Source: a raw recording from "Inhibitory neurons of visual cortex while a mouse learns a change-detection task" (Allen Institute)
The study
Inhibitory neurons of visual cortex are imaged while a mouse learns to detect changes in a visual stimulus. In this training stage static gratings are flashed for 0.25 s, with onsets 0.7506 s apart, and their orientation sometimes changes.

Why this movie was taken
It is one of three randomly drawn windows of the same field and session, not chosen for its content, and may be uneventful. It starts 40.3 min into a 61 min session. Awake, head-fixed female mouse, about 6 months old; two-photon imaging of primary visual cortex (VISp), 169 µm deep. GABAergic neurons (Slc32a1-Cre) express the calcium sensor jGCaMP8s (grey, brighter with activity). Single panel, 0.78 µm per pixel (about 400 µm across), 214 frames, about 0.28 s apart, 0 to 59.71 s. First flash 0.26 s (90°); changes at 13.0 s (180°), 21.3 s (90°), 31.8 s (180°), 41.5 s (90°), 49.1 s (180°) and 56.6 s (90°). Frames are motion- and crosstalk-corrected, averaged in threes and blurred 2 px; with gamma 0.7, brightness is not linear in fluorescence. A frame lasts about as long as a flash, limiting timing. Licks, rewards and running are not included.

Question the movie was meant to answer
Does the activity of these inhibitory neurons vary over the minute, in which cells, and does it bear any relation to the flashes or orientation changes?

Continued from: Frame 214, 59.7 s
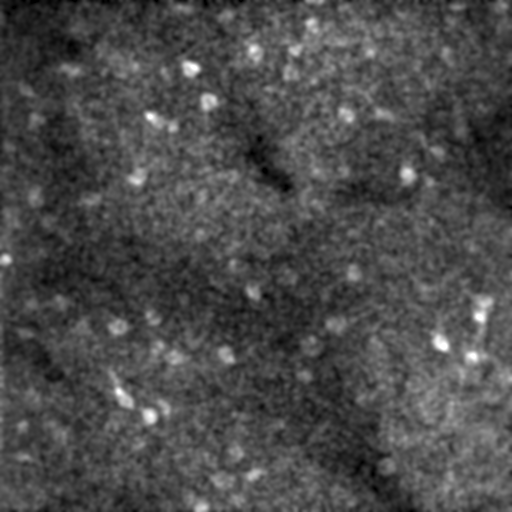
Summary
GABAergic interneurons in upper visual cortex restrain excitatory cells, which are invisible here. When labelled neurons spike, calcium entry brightens jGCaMP8s. Their activity varies on two time scales: a small lift with the flashes, and larger shared waves.

The haze of fine processes is on average about 15% brighter 0.2 to 0.4 s after a flash begins than just before the next one. The rhythm is plainest from 7.6 to 15.1 s, when all ten flashes are followed by a lift.

Strong waves, each lasting about two seconds, raise the haze by half or more at 26.1–28.3, 30.6–32.0, 34.8–35.9 and from 58.9 s to the end. Weaker or shorter ones come at 5.9–6.4, 17.7, 20.2–20.7 and 45.7–47.9 s. In the strong waves about half to two thirds of the bright somata rise by more than a fifth, some doubling; in the weak ones most change little. The tissue slips sideways by 2 to 5 µm at about 31, 35 and 59 s, so the mouse probably moves then, and arousal or movement probably drives these waves. Behaviour was not supplied.

A few cells differ. A thin cell near the lower left margin rises above four times its usual level at 37.0 s and fades over about two seconds. The lower-edge neuron has brief rises at 16.8, 36.7–37.0 and about 47.3 s. A left-margin neuron stays very bright from about 28 to 39 s. Axial movement probably contributes to many small soma changes.

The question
The movie answers this in large part. Activity varies, in the processes and in many somata (compare 33.9 with 31.1 s, and 57.5 with 59.7 s).

It bears a relation to the flashes. The haze follows the flash rate far more than other nearby rates, here and in the two other windows of the session, and about three quarters of flashes are followed by a lift. It is not direct screen light, which would peak during the flash rather than as it ends. Among somata only a minority show this rhythm clearly.

No consistent relation to orientation changes appears in this minute. Single-frame lifts follow the changes at 21.3, 31.8, 41.5 and 56.6 s, but repeated flashes gave similar ones, the change at 49.1 s gave almost none, and no group of somata switched on. Most waves began seconds from any change. Short responses in single cells could be missed, because a frame lasts as long as a flash.

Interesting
1. Strong waves involve cell bodies and processes together, and three coincide with tissue shifts. In other work, locomotion raises baseline activity in most somatostatin and VIP cells (PMC5946730). I am confident of the waves and moderately so of the movement; focus or blood-volume changes could add to the brightness. Running, pupil and licking records, with a calcium-insensitive fluorophore, would test it.

2. The flash rhythm is clear in the population but weak in most cells, perhaps because many inputs and processes are summed. Across the three windows, sixteen orientation changes gave slightly larger haze lifts than repeats, at the edge of significance and not in this window. Averaging over the whole session at full rate would show whether changes add anything.

3. Neurons differ in time course. In the close pair the upper cell follows each wave, while the lower climbs more slowly and peaks at 32.5 s; the left-margin neuron stays high across three waves. They could be different classes, or receive different neuromodulation. Confidence is moderate for the time courses and low for the cause; mFISH identity would test it.

